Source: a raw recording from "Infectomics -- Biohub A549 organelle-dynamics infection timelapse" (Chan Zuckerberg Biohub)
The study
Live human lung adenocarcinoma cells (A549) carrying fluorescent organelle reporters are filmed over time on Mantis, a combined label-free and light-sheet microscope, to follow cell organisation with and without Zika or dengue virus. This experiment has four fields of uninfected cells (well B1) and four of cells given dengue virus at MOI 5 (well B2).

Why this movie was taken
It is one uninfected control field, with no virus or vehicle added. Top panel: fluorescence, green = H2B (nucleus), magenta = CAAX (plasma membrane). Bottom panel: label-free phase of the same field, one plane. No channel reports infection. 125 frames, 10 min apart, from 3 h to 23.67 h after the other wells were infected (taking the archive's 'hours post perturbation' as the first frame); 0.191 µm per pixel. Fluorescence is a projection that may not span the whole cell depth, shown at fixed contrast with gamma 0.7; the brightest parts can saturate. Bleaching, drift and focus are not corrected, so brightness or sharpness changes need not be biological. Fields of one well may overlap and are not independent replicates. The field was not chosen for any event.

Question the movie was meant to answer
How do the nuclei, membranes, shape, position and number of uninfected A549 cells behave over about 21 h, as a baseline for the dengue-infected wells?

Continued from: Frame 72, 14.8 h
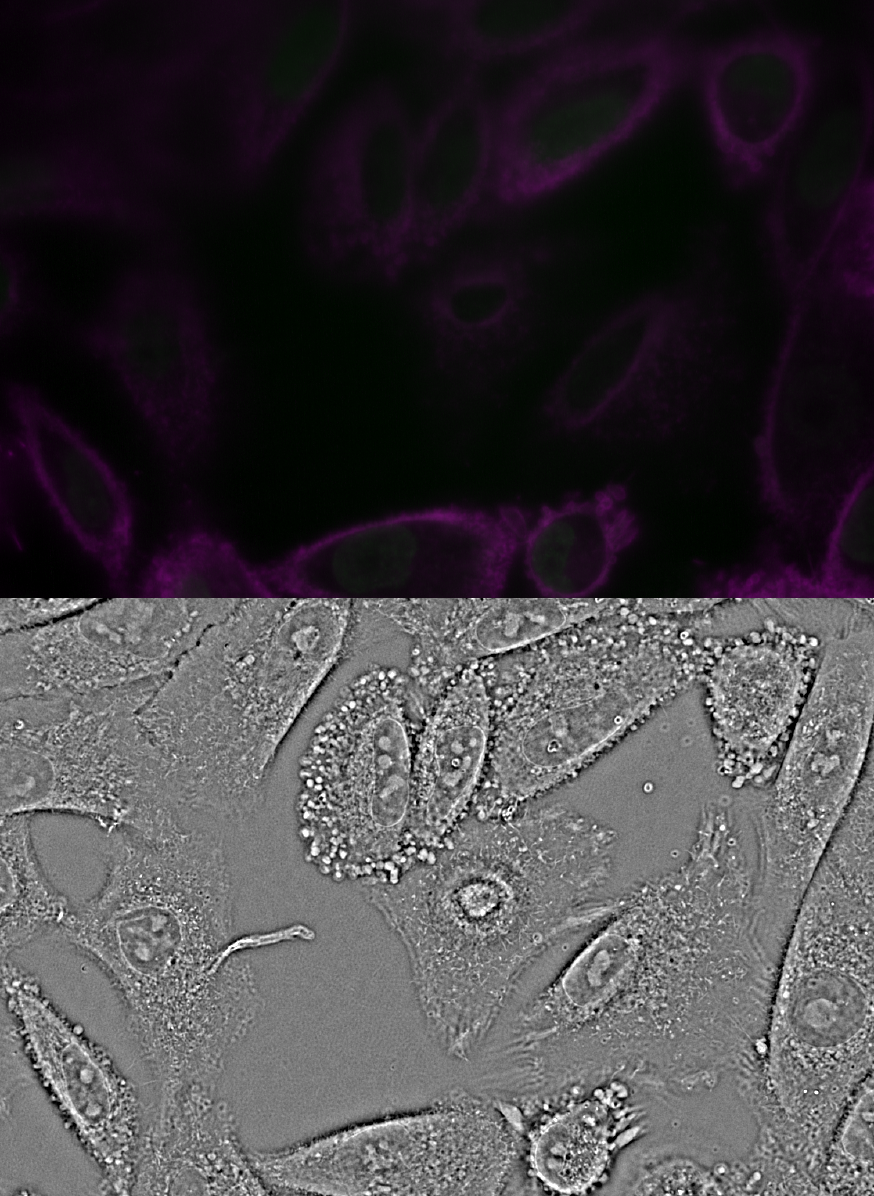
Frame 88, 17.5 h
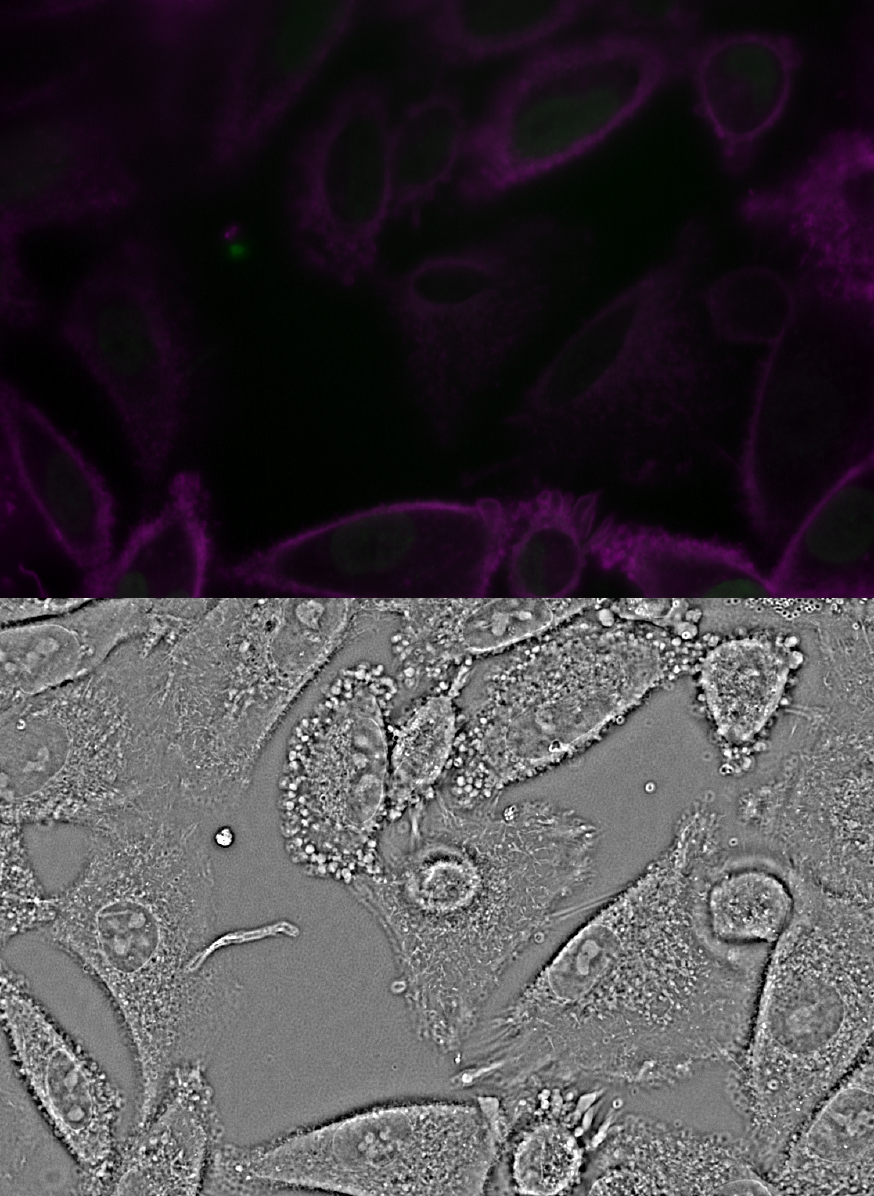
A spread cell beside the crowded group's compact, granule-rich neighbour rounds up without any sign of chromosome condensation. It narrows to a spindle by 15.7 h and pulls its long ends in by 16.2 h. Its H2B is still a smooth oval nucleus at 16.0 h, when the cell is already contracting, then drops out of view by 16.5 h. It remains a refractile sphere, slightly angular by 17.5 h, with no plate or furrow, so detachment or early death is likelier than mitosis, though the nucleus may simply have risen out of the imaged depth. A CAAX-bright neighbour spreads into the vacated substrate, probably because contact no longer limits its lamella.

In the group, the narrow middle cell shortens gradually, and retraction fibres appear at its lower end from about 16.2 h. Actomyosin is probably pulling its body in; its nuclear area also falls by about a third.

The flat cell's refractile nuclear mound persists and becomes broader and oval while the lamella stays attached, which weakens the case for apoptosis further. The knobbed cell at the bottom stays rounded for about three hours with diffuse H2B and fibres, which argues against mitosis, while a CAAX-bright cell advances to its side.

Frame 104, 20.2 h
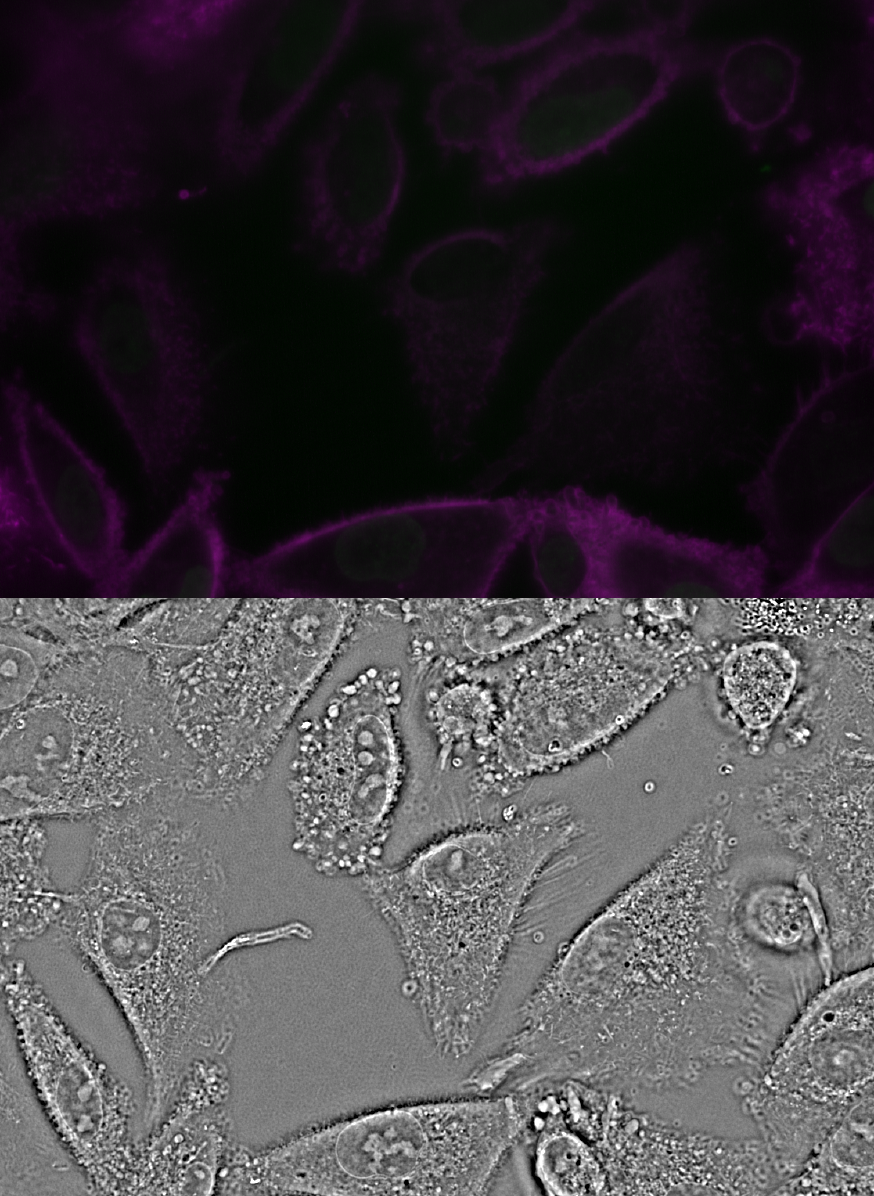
The flat cell is respreading its nuclear region while pulling in one side. Its compact mound becomes a broad oval by 18.8 h, and by 20.2 h phase shows a low nucleus with nucleoli inside, which makes apoptosis very unlikely. From about 19.3 h the cell withdraws its broad lamella, leaving parallel retraction fibres beside a straight margin. Actomyosin is probably tightening that edge between remaining adhesions.

The sphere does not divide. It becomes smaller and grainy by 18.8 h and pushes out a bud near 19.2 h, while a faint CAAX rim still encloses it. After about four hours round, normal mitosis is unlikely; detachment, arrest or death fits better, but none is proven.

In the group, the narrow middle cell keeps shortening into a granular, rounded body and parts from its granule-rich neighbour, exposing a gap; its H2B area falls to less than half. The compact cell at the group's far end also rounds, and its H2B dwindles from a crescent to a small patch of about 30 µm² by 18.8 h. Neither nucleus brightens as it shrinks, so the chromatin is either degrading or leaving the imaged depth; mitotic condensation is not supported. At the bottom, the knobbed cell becomes oval as the CAAX-bright cell spreads against it.

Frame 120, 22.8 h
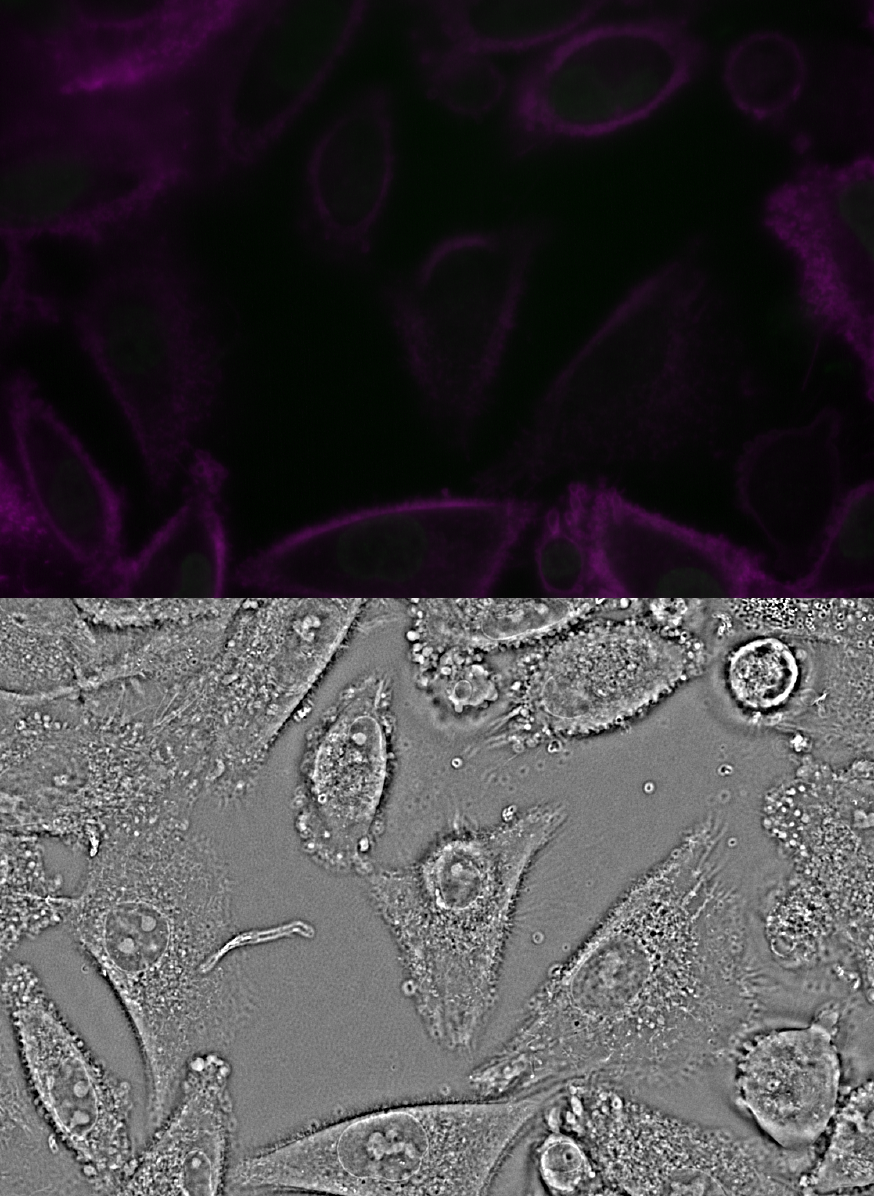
The spread cell beside the large fan-shaped lamella rounds up. Its sheet withdraws mainly from 21.0 to 22.0 h, leaving a compact body with a CAAX-lined knob. Its H2B stays faint but diffuse as it rounds, for as long as it can be seen, to about 22 h, so mitosis has no support, though later condensation could be too dim to detect.

At the group's far end, the compact cell changes from a teardrop to a sphere by about 22.0 h, and its granular interior separates from its refractile rim by smooth pockets. Its last compact patch of H2B is gone by about 21.5 h. With vacuoles or blebs and no visible chromosomes, injury or death is likelier than mitosis, unless the nucleus lies outside the imaged depth. The shortened middle cell shrinks further. The long, granule-rich cell between them stays spread, but its nucleus bends into a kidney shape around a granular mass.

The flat cell's nuclear region rounds back into a refractile mound, so its respreading was temporary, probably reflecting fluctuating tension. The earlier undivided sphere loses its continuous CAAX rim between 21.5 and 21.8 h and ends as a rough, granular body beside the knobby-edged CAAX-bright cell, which suggests collapse or lysis without proving death.

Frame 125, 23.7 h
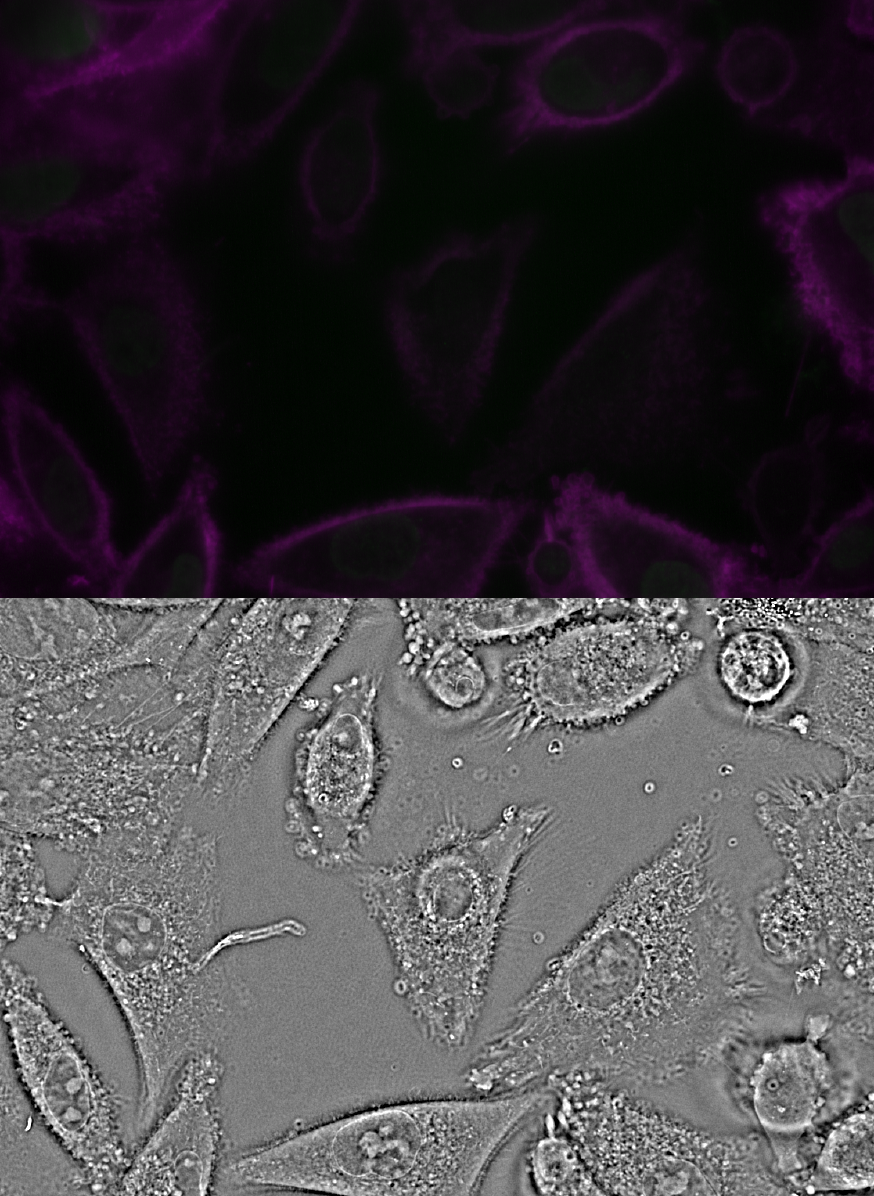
The cell beside the large fan-shaped lamella keeps shrinking without dividing: mainly from 23.3 h its body narrows between a beaded knob and a stalk, and phase blurs around it. Loss of adhesion or injury now looks likelier than mitosis, though H2B is too faint to exclude condensed chromatin. The sphere at the group's far end becomes more coarsely compartmented from about 23.2 h, with no H2B body returning, which suggests vacuolation and weakens the case for mitosis further, but does not prove death. Its long neighbour stays spread while its kidney-shaped nucleus becomes more deeply notched.

The flat cell's nuclear mound broadens and loses refraction again, supporting fluctuating tension. Its upper margin changes from a smooth arc to fine spikes, probably retraction fibres as that edge slips back. The knobby CAAX-bright cell flattens its refractile edge into a spiky lamella by 23.5 h, repeating the ruffle-to-lamella cycle.

Across the movie, two cells divided, both before 6.2 h, one leaving a long-lived H2B thread between its daughters; no cell that rounded later was seen to divide. Rounding, retraction and possible injury occur here without virus, so these alone cannot identify a dengue effect.

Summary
These A549 cells hold their shape through a balance of adhesion, actin-driven protrusion and actomyosin tension, inferred here from shape alone. At 3 h they form flat, partly overlapping groups facing bare substrate. From 3.2 to 5 h their margins alternate between ruffling, flattening and retracting within tens of minutes, with little net advance; real migration is clearer between 9.5 and 12.2 h. Two cells divide early. One is in prophase at 4.8 h, condensed by 5.0 h and furrowed by 5.5 h; its gap-facing daughter refills the retraction-fibre footprint by about 7.0 h, while an H2B thread, probably a chromatin bridge, joins the sisters from about 6.0 to 9.0 h. The other rounds by 4.7 h at the field edge and reappears as two nucleated cells by 6.0 h; one of these rounds again by 10.0 h.

From 8.3 h the crowded group loosens. Cells withdraw their rears, lose overlap and become compact and granular by 14.8 h. Several then round for hours without dividing, and some lose their visible H2B without any condensation. By 23.7 h separated cells coexist with still-spreading neighbours and several probably injured ones.

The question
The movie answers partly. Membrane and shape are answered best: margins cycle quickly, and cells shift from flat and overlapping (3.0, 3.8 h) to compact and separated (14.8, 23.7 h). Position changes mostly through local retraction, with modest migration. Nuclei are mainly in interphase, with two early divisions (4.7–6.2 h), and some change shape or turn. Later chromatin state is poorly answered: most nuclei lose two-thirds or more of their H2B signal by 4.8 h, mainly by bleaching, and rounded cells may lift nuclei out of the imaged depth. Cell number is not answered: cells cross the field edge, and death is unproven. Other uninfected fields of the same well end with similarly rounded, separated cells, so the late decline is not peculiar to this field, but they are not independent replicates. This movie alone gives no rates and no dengue comparison.

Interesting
1. Several cells stayed round for hours without dividing, mostly after 14 h, including one that rounded with a smooth nucleus at 16.0 h, and a newly divided daughter rounded again by 10.0 h. They could be detaching, arrested or dying, perhaps from light stress: strong illumination prolongs mitosis and harms cells in other live imaging (PMC10620154), and bleaching here is heavy. The rounding is certain, its cause is not. Compare unilluminated or lower-dose wells, and add caspase, membrane-integrity and phospho-histone H3 markers.

2. Sister nuclei stayed joined by an H2B thread for about three hours, and the cytoplasmic bridge outlasted it. The teardrop nucleus favours a chromatin bridge holding back abscission, as in other mammalian cells (PMC8699595), but H2B outside chromatin can also mark bridges (PMC6912571). Confidence is moderate, from one division. Test with a DNA dye, lamin and Aurora B imaging, and count bridges across fields with and without virus.

3. Nuclear shape follows cell compaction in both directions. The lobed nucleus at 3.0 h smooths toward an oval by about 14 h, whereas the brightest nucleus becomes a crescent by 12.2 h and a long cell's nucleus turns kidney-shaped by 22.8 h, each beside granular cytoplasm. Organelle crowding may indent nuclei as cells contract, but turning or sampled depth could contribute, so confidence is low to moderate. Test with three-dimensional lamin and organelle imaging, with and without myosin inhibition.

